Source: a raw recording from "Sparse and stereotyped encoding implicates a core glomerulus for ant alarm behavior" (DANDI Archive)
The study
The authors image odour-evoked calcium signals in the antennal lobe, the brain's first smell centre, of living clonal raider ants (Ooceraea biroi). They ask how alarm pheromones are represented across its glomeruli, and how alike this is between individuals.

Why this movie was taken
It is one of many recordings of alarm pheromones, general odorants and controls in different ants, and was not picked for what it shows. This is a negative control: paraffin oil alone, given from 2.3 to 7.3 s. The ant is an adult worker, about 97-104 days old (ie1-DsRed, ObirOrco-QF2, 15xQUAS-GCaMP6s), with GCaMP6s in olfactory sensory neuron axons; it brightens as calcium rises. Right antennal lobe, two-photon; up is lateral, right is anterior, but the picture may be rotated or mirrored. Left panel: fluorescence, with dim planes brightened. Right panel: largest rise among the planes over the first two volumes, black 0% or less to white +150%; falls are not shown. 40 volumes, about 1.2 s apart, 0 to 47.18 s; 0.385 µm per pixel. Each frame projects 8 of 33 planes (35-140 µm deep, 15 µm apart), so depth is lost and tissue between planes is missed. Sideways movement was corrected; depth drift and bleaching were not. Movement or drift can cause speckle, patches or bright edges at right.

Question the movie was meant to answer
Does fluorescence in the lobe change when paraffin oil alone is given, and if so where and when?

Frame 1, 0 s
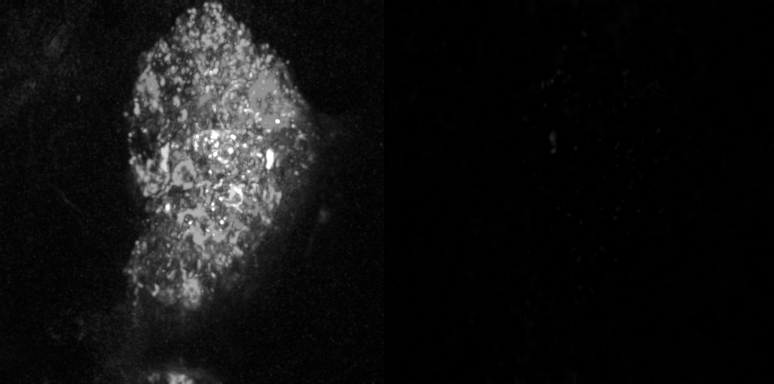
The sensory axon terminals in this right antennal lobe are in their resting state before the stimulus. Olfactory sensory neurons send axons from the antenna into the lobe. In insects generally, neurons sharing a receptor converge on the same glomerulus, where they synapse with projection neurons and local interneurons. GCaMP6s is driven through Orco, the co-receptor that odorant receptors need, so the lobe stands out as a dense mass of labelled neuropil while the surrounding brain stays dark. A labelled piece at the medial edge may belong to the opposite lobe.

When an odour makes these neurons fire, spikes open calcium channels in their terminals and GCaMP6s brightens. Paraffin oil is the odour solvent, so this trial asks whether delivery itself, solvent traces or spontaneous firing raises calcium.

The broad patches, loops and bright puncta are probably glomerular neuropil, axon bundles and varicosities overlaid from several depths. Their uneven brightness need not mean activity, since it also reflects GCaMP6s expression, axon density and resting calcium. The change map is almost empty, as expected because this volume is half of its own baseline. One faint elongated spot beside a bright axonal profile could be a small spontaneous fluctuation or slight movement.

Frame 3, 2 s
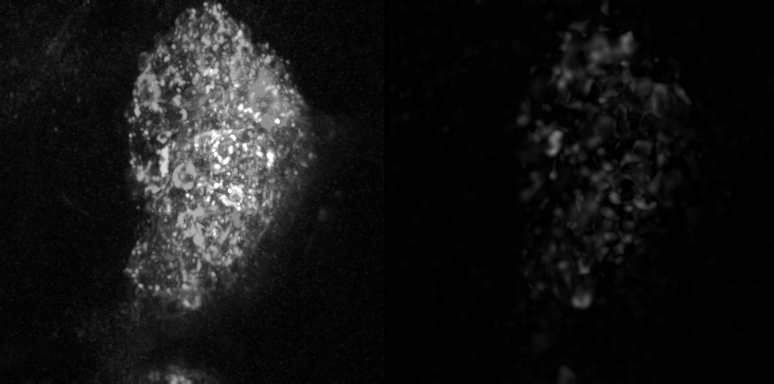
The lobe appears to have shifted in depth as the oil pulse begins, so this frame does not show a clear calcium response in the sensory terminals. Between the two baseline volumes the axons barely changed. Then, within one volume, different axonal profiles came into view throughout the lobe: the bright elongated one on the anterior side shrank, medial neuropil thinned out, and a small loop appeared on the posterior side, near the strongest apparent rise.

Firing in one receptor class should brighten its glomerulus while leaving its anatomy in place. Here gains and losses are mixed, and the rises are scattered fragments reaching the medial piece as well. It is also early for an odour: in recordings of alarm pheromones given at the same time, four of five showed a clear glomerular rise, and it started only at 5–8 s.

A brain pushed along the imaging axis, perhaps by muscle contraction or haemolymph pumping, would do this. A step at this same volume is among the largest in three of those five recordings too, so it is probably tied to the valve, the airflow or the start of the trial, not to chance alone. Weak calcium rises could be hidden underneath. The faint spot at 0 s lies near this posterior loop, which favours slight movement for it too.

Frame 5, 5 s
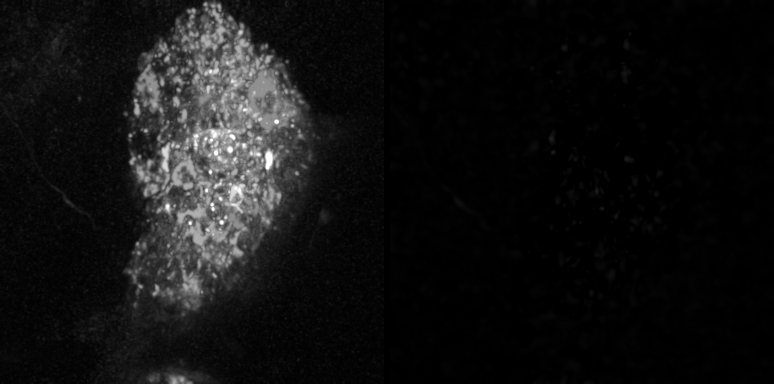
The lobe has returned close to its resting depth while oil is still being delivered, and the sensory terminals show no calcium rise. The displaced anatomy held through 4 s, then reverted within one volume: the anterior axonal profile is large and bright again, the posterior loop has lost its displaced form, and the medial neuropil has filled back in. Apparent rises vanished together across the lobe and in the medial piece.

This supports the movement reading. Receptor adaptation could lower calcium during a continuing stimulus, but it would not restore the earlier anatomy, and GCaMP6s usually dims gradually. A brief muscle contraction that then relaxed is a possible cause, though the ant itself is out of view.

With anatomy again matching baseline, no glomerulus stands out; only weak specks remain, probably residual misalignment or noise. This quiet rules out a lasting response to the onset of airflow, but it says little about odour, because clear glomerular rises in companion alarm-pheromone recordings begin only at about 5–8 s. A thin fibre posterior to the lobe is clearer, perhaps a stray labelled neurite or a trachea, and its slight rise may be a small remaining shift.

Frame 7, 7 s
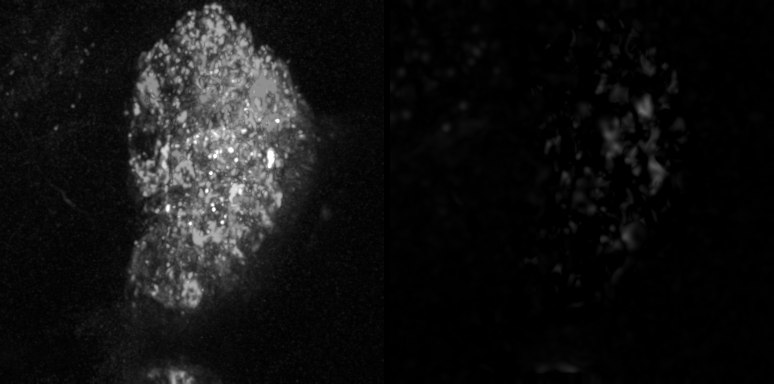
The lobe is probably moving in depth again as the oil pulse ends, so the new rises are not good evidence of a response in the sensory terminals. At 6 s the axonal anatomy has already begun to change, with modest rises in the central and posterior neuropil. By 7 s the change has gone further and the rises are larger and more widespread, strongest in anterior patches. The posterior-central loop has broken up and the medial neuropil looks fuller.

Puncta also appear in the tissue outside the lobe from 6 s, and the edge of the medial piece brightens, which a glomerular response would not explain. The bright anterior profile stays large and the medial neuropil does not thin, so this displacement is probably in the opposite direction to the one at 2–4 s.

The timing still calls for caution. In the same ant, the response to 4-methyl-3-hexanol also starts at about 7 s, and the strongest anterior patch here, about 50% above baseline, overlaps the glomerular region that responds most to that alarm pheromone. A real response to traces of odour or to airflow therefore cannot be excluded from this volume alone. In that odour recording the rise keeps growing for several volumes, so growth or slow decay with the anatomy restored would support calcium.

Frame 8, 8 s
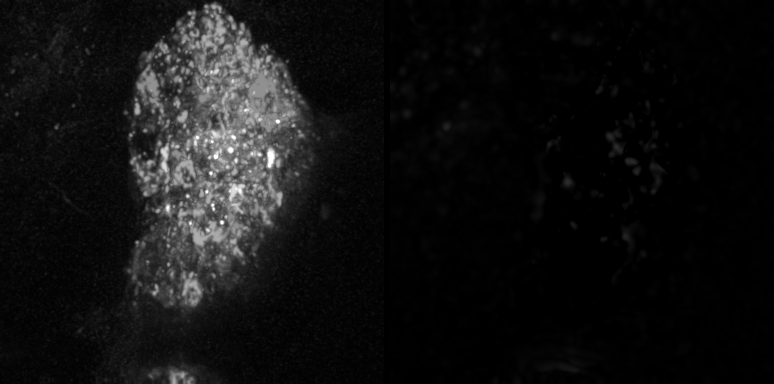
The lobe begins to settle back just after the oil pulse ends, and the sensory terminals show no lasting calcium rise. Within one volume the broad anterior rises, including the strongest patch, almost vanish, while the posterior-central loop starts to regain its shape. The puncta outside the lobe dim at the same time, and the edge of the medial piece drops to faint streaks. The axonal anatomy still resembles 7 s more than baseline, so the return is only partial.

This joint change favours movement over receptor neurons falling silent, which should not restore anatomy or affect unrelated tissue. The comparison with a true odour response is stronger still: in the same ant, 4-methyl-3-hexanol roughly doubles the rise in this anterior region between 7 and 8 s, to nearly 200%, whereas here the region falls from about 13% to about 1%. A brief, weak GCaMP6s signal could still have come and gone within a single volume.

Weak, small remnants persist at several of the 7 s sites in the central and anterior neuropil. They are probably incomplete realignment, although a small residual calcium signal remains possible.

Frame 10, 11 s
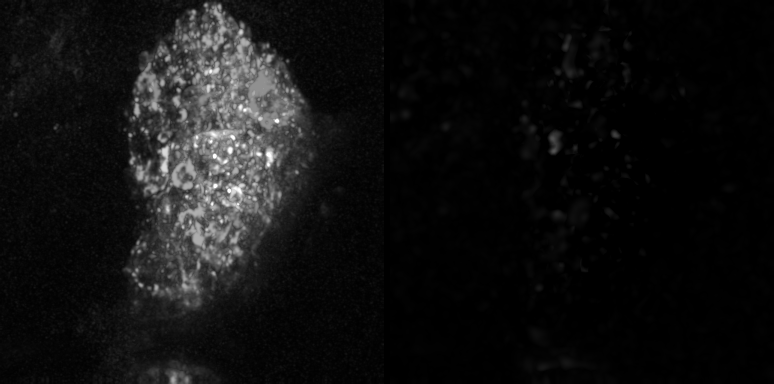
The lobe first completes its return to resting depth, then is displaced again about 4 s after the oil stopped, so neither step is good evidence of odour-evoked calcium in the sensory terminals. By 10 s the axonal anatomy closely matches baseline and the remnants have nearly gone, leaving a few specks. This is the trial's best test of a response: in the same ant, glomeruli responding to 4-methyl-3-hexanol are near their peak at 10 s, while the same regions here show no rise.

By 11 s the bright anterior profile has shrunk, the medial neuropil has thinned to a beaded rim, and a small loop has appeared on the posterior side, with the strongest apparent rise close by. The thin fibre is nearly lost and the medial piece changes shape too. This closely resembles the 2–4 s displacement, so the brain probably moved in the same direction again.

Its recurrence after the oil shows that delivery is not needed for such a shift, although the first one may still have been triggered by it. Spontaneous muscle contraction or haemolymph pumping is possible, but still a guess.

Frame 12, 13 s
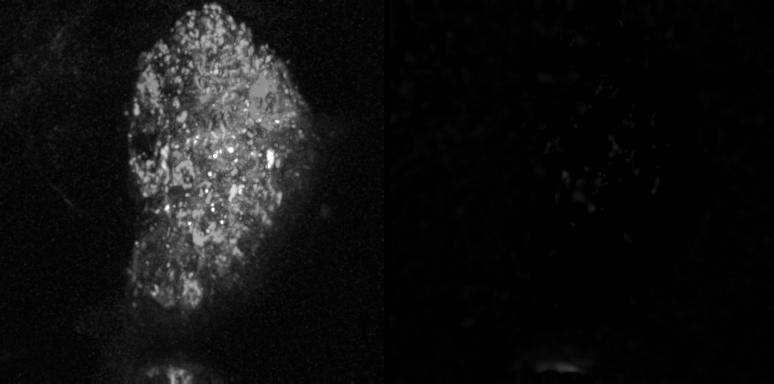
The lobe stays displaced through 12 s and then swings past its resting depth to the opposite side by 13 s, so the sensory terminals again show no clear, lasting calcium rise. At 12 s the medial neuropil is still a beaded rim and the small posterior loop persists, yet the anterior axonal profile is already bright and the thin fibre faintly visible. Different depths had probably recovered unequally, either because the tissue deforms or because it moved while the planes were being scanned.

At 13 s the posterior-central ring has broken up and the axonal anatomy resembles 7–8 s more closely than baseline, which makes this a second excursion in that direction. Apparent rises are strongest at 12 s, especially beside the posterior loop, and nearly vanish at 13 s as that loop disappears and the medial neuropil fills in. This favours movement over calcium clearance, although a weak, brief signal could be hidden. The anterior rises of 7 s do not return although the anatomy does, so depth alone does not fix the size of an apparent rise; the lobe has also dimmed by about 12% since the start, which would mask weak ones.

The medial piece behaves differently: the rise along its edge strengthens at 13 s. A thin edge streak suggests it has not realigned with the lobe, but independent activity in that piece cannot be excluded.

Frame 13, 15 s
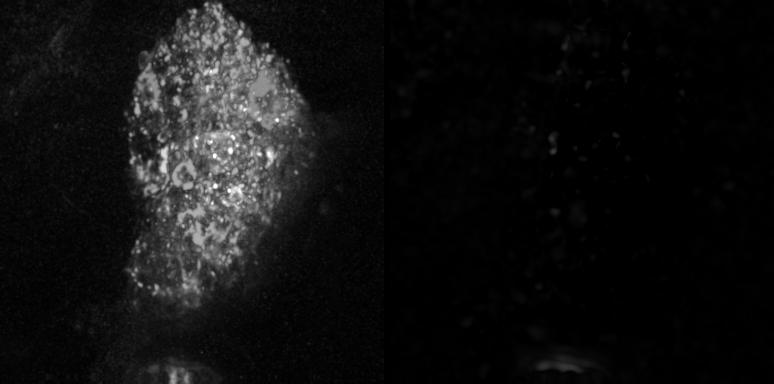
The lobe has been displaced in depth again, about 7 s after the oil stopped, so this volume shows no clear calcium response in the sensory terminals. Within one volume the bright anterior axonal profile shrinks, the medial neuropil thins to a beaded rim, the small posterior loop returns and the thin fibre fades. These are the marks of the 2–4 s and 11 s shifts, making this a third displacement in probably the same direction. The irregular intervals and lack of any consistent link to the oil fit intermittent movement by the ant, perhaps muscle contraction, although its source is out of view.

Apparent rises are weak and scattered, the clearest again beside the small posterior loop, where newly exposed axons would explain it. The posterior-central ring becomes sharper without a matching rise, so it need not be more active.

The medial piece keeps its edge rise, now broader and in arcs, although the lobe has swung from one side of its resting depth to the other. Its thin outline still suggests a separate, lasting shift, but activity there remains possible.

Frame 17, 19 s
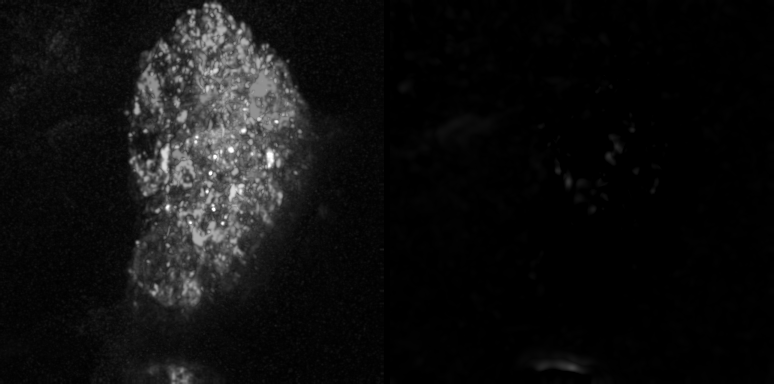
The lobe stays displaced through 18 s, then swings past its resting depth by 19 s, with no clear calcium response in the sensory terminals. The axonal anatomy barely changes from 15 to 18 s, so this shift lasts longer than the earlier ones. Scattered rises strengthen across the lobe at 17 s and fade at 18 s. A small further push is the likeliest cause, although brief spontaneous firing in a few terminals is possible.

At 19 s the anterior axonal profile enlarges and the medial neuropil fills in, but the posterior-central ring breaks up and new rises cluster in the central neuropil. The anatomy closely matches 8 and 13 s, so this is an overshoot in the same direction, though a local calcium rise cannot be excluded. A faint rise also appears posterior to the lobe, where a receptor response would not be expected.

The labelled terminals have also been dimming steadily: by 19 s the lobe has lost about 15% of its starting brightness. Bleaching or slow drift is the likely cause, although a fall in resting calcium would look the same. Weak rises would now be hidden beneath this loss. The medial piece keeps its edge rise, now narrowed to a thin arc, favouring lasting misalignment over activity.

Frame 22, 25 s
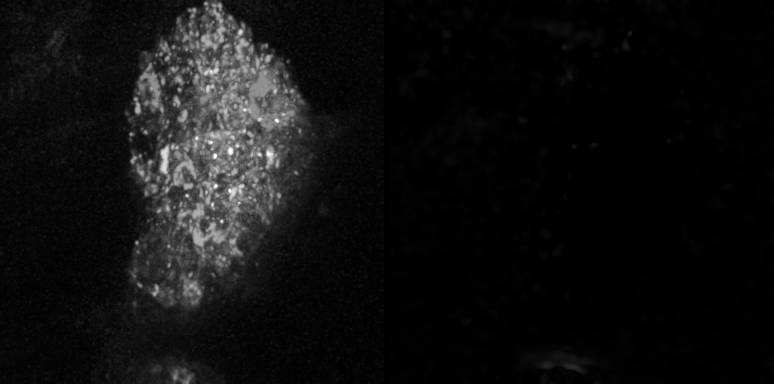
The lobe rocks slightly in depth around its resting position, well after the oil, and the sensory terminals show no clear lasting calcium rise. By 21 s the posterior-central ring has re-formed and the central rises have shrunk to two small spots. They grow slightly at 22 s, and at 23 s the ring breaks up again as a cluster returns at much the same sites as at 19 s. By 24 s the ring is whole and the cluster almost gone. This repeated pairing of anatomy and apparent rise supports the small overshoot proposed at 19 s. The two spots outlast the ring's first recovery, however, so local spontaneous firing there remains possible.

By 24–25 s the bright anterior profile has shrunk, probably a slight shift the other way. The medial piece's edge rise almost vanishes at 24 s and returns weakly, in arcs, at 25 s. Its misalignment is therefore not fixed, as I had suggested, but changes as the brain moves.

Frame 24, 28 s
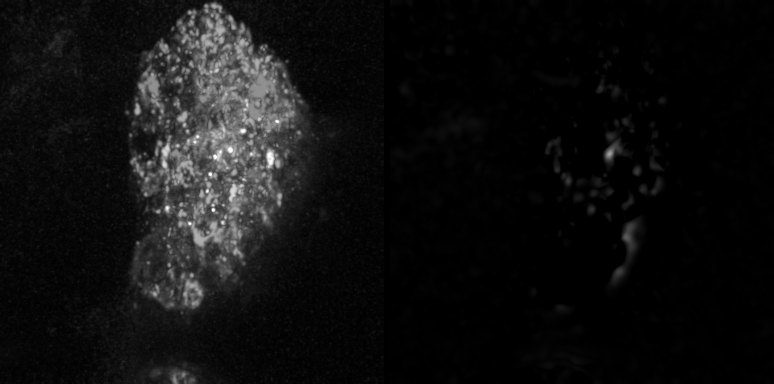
The lobe rests quietly through 27 s, then shifts in depth again by 28 s, about 21 s after the oil stopped. At 27 s the axonal anatomy hardly differs from 25 s, and one small spot brightens in the central neuropil. It lies where spots appeared at 21–23 s, and the lobe has already moved slightly toward the depth it held then, so alignment is the likelier cause; a brief spontaneous calcium rise in a few terminals remains possible.

By 28 s the posterior-central ring has broken up and scattered rises surround that spot, now larger. This resembles the overshoots at 19 and 23 s, but adds a smooth, curved band of rise along the lobe's anteromedial margin. Its position suggests labelled neuropil displaced into previously dark tissue. A calcium rise in a marginal glomerulus cannot be excluded; it should persist once the anatomy realigns.

The medial piece's edge rise strengthens at 27 s and nearly vanishes as the lobe shifts, again favouring changing alignment over activity there.

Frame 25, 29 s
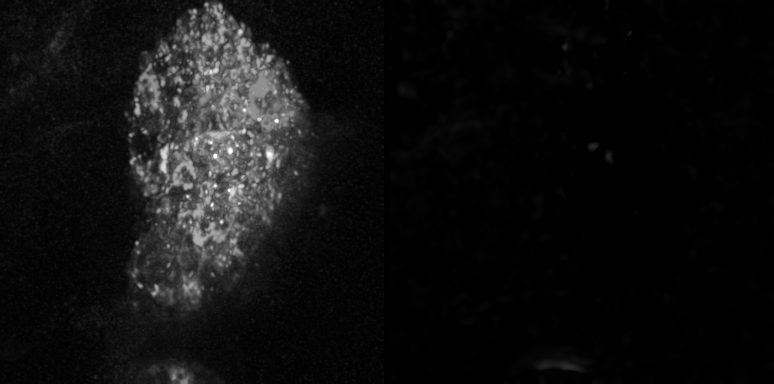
The lobe moves back close to its resting depth within one volume, and the sensory terminals show no lasting calcium rise. The posterior-central ring re-forms and the scattered rises almost all disappear.

The smooth band along the anteromedial margin vanishes with them, failing the test set at 28 s: a strong calcium rise in a marginal glomerulus should have left some decaying GCaMP6s signal. Labelled neuropil briefly displaced into dark tissue is the likelier explanation, although a weak, brief rise could have faded in 1.2 s.

Two small spots remain in the central neuropil, one where the strongest central rise was at 28 s. They lie among bright puncta, probably varicosities, where a slight residual shift could produce them; local spontaneous firing is still possible. The medial piece's edge rise returns as a thin arc as the lobe realigns, again pointing to alignment, not activity.

The thin fibre posterior to the lobe is still barely detectable, as it has been since about 19 s. Slow drift has therefore probably carried that tissue out of the imaged planes beneath the faster swings.

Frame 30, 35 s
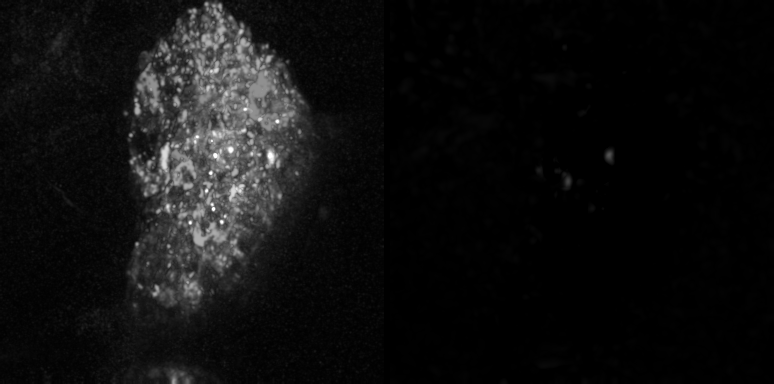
The antennal lobe rests through 30 s, then moves between two slightly different depths, so the sensory terminals still show no clear odour-like calcium response, now about 28 s after the oil. At 31 s scattered rises appear across the lateral and central neuropil. At 33 s only a few compact spots remain; at 34 s scattered rises return, and at 35 s the compact spots are back.

The anatomy changes in step. At 33 and 35 s nearly the same chain of bright puncta, probably varicosities, crosses the central neuropil, the posterior-central ring is less open, and the lobe lies at nearly the same depth. At 34 s much of that chain is gone and the ring is clear again. Such reversals favour rocking movement over waves of firing.

One rise at 33 and 35 s lies on the ring. The other repeats a central spot from 29 s, beside bright puncta, but is absent at 30 and 34 s, which suggests alignment; intermittent spontaneous firing remains possible. The medial piece's edge rise is lost by 33 s, while the thin posterior fibre, barely detectable from about 19 to 30 s, returns faintly at 31 s and is clear again at 35 s. Slow drift in depth probably underlies both, separately from the faster rocking.

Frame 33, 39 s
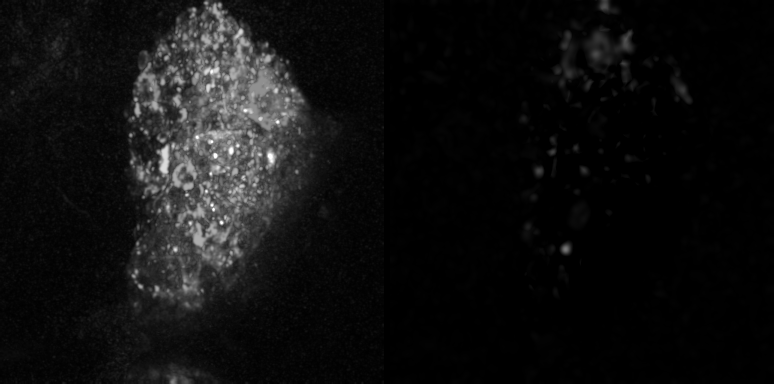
The lobe holds still through 36 s, then shifts in depth by 38 s and stays there at 39 s, so about 31 s after the oil the sensory terminals still show no clear odour-like response. At 38 s the posterior-central ring opens, a small loop replaces the patch in the posterolateral neuropil, and the medial neuropil thins to a beaded rim, partly recalling the 2–4 s displacement.

The two compact rises of 33–36 s, on the ring and beside the bright central puncta, vanish as this anatomy changes, strengthening the alignment explanation for both. New rises are scattered widely, with a streak along the anterolateral margin. Broad, smooth patches at the lateral end persist in both volumes and could include calcium rises in glomeruli there. Because the displacement persists too, their duration does not separate firing from movement; realignment would.

One event does not fit the shift. At 39 s a single punctum appears in the medial neuropil, more than 60% above baseline, where none was visible at 38 s, although the lobe holds nearly the same depth in both volumes and the fibres around the punctum look alike. A sudden calcium rise in one varicosity could do this, as could a bright particle or organelle moving into the plane.

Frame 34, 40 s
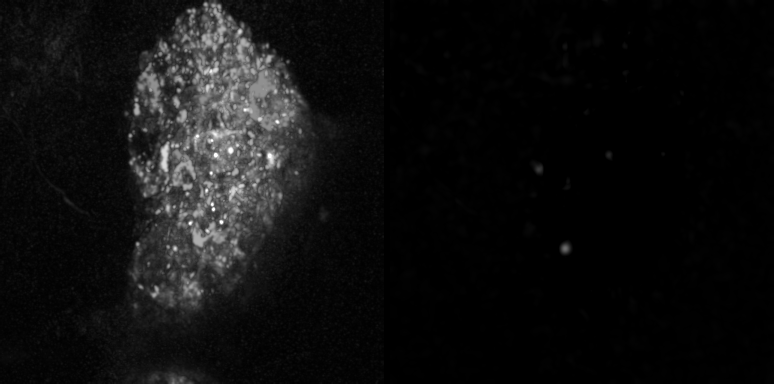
The lobe moves back toward its resting depth within one volume, about 33 s after the oil stopped, and the sensory terminals again show no odour-like response. The thin posterior fibre sharpens, the medial neuropil fills in and the posterior-central ring loses its open form. The broad lateral patches and anterolateral streak fade almost completely at the same time. This is the realignment test left open at 39 s, and it favours movement: strong, sustained calcium in lateral glomeruli should have left more GCaMP6s signal, although the faint traces there could hide a weak response.

Weak rises beside the bright central puncta and on the ring return, resembling the 33–36 s pattern, so they probably follow depth.

Two compact spots differ. The medial punctum that appeared at 39 s keeps its place and nearly all its rise through the shift, although the anatomy around it changes, so simple misalignment explains it poorly. Sustained calcium in one varicosity, or a bright particle that arrived and stayed, fits better. A weaker spot near the posterior margin also keeps its place; it was already present at 38–39 s and at the similar depth of 34 s, so it may depend more on depth.

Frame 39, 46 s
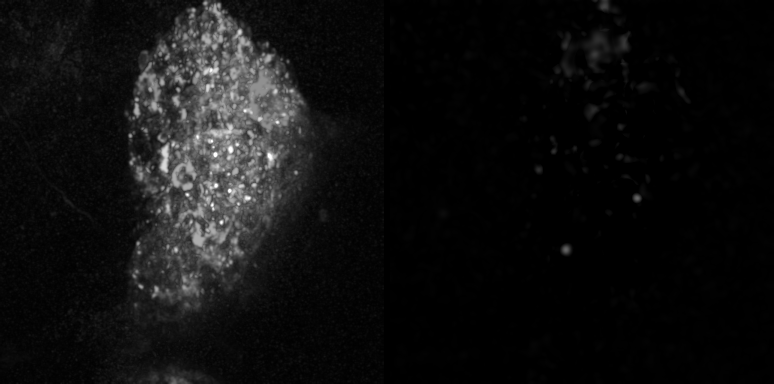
The lobe stays near its resting depth through 45 s, with slight rocking, then shifts by 46 s, about 39 s after the oil stopped. The sensory terminals show no clear odour-like response. The posterior-central ring opens at 44 s, narrows at 45 s and reopens at 46 s, when different bright puncta, probably varicosities, come into view in the central neuropil.

At 46 s, smooth rises reappear at the lateral end with a streak along the anterolateral margin, as at 38–39 s. Their return with a similar ring favours recurring movement, although the medial neuropil is less thinned this time and lateral calcium rises cannot be excluded. A new compact rise lies at a newly visible punctum, so exposure at a different depth would explain it.

The compact medial spot keeps its place and nearly its brightness throughout, staying about 50–70% above baseline even as the 46 s shift changes its neighbours. Misalignment should have made it vary with depth, as the central and lateral rises do. A lasting calcium rise in one varicosity is possible, but its steadiness gives no sign of discrete firing bouts, and a bright particle or aggregate that moved into place would look the same. The central spot fades by 45 s, while the posterior one varies weakly.

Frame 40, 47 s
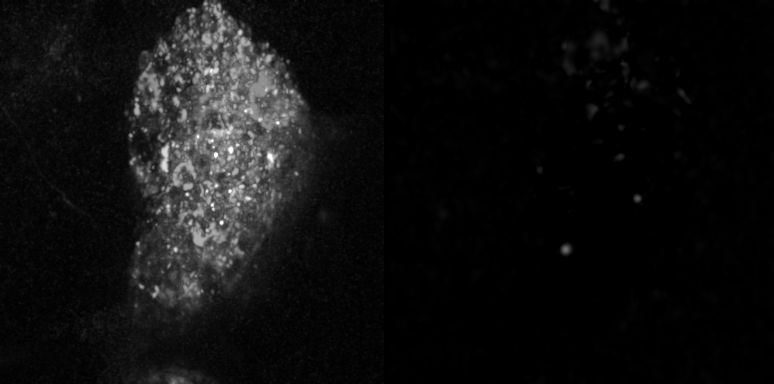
The lobe is probably moving part of the way back toward its resting depth as the recording ends, about 40 s after the oil stopped, and the sensory terminals show no odour-like response. The posterior-central ring becomes an arch, and several bright puncta exposed at 46 s dim. The broad lateral rises weaken in the same volume, while the anterolateral streak only fades slightly. Movement explains these joint changes, although decaying calcium in the lateral terminals would look similar.

The compact medial spot still sits on a discrete punctum, probably a varicosity, and barely changes. It has now held steady for seven seconds or more across different depths, which fits sustained local calcium or a stationary bright particle better than misalignment. The central spot new at 46 s persists with its punctum still visible.

Across the movie, apparent rises mostly come and go with anatomy and recur long after delivery, so paraffin oil evokes no clear, sustained calcium response here. The lobe ends about 16% dimmer than it began, nearly all of it lost by about 20 s, so weak responses could be hidden. Brief ones remain possible too, especially during the displacement at 6–7 s, when odours in companion recordings begin to take effect.

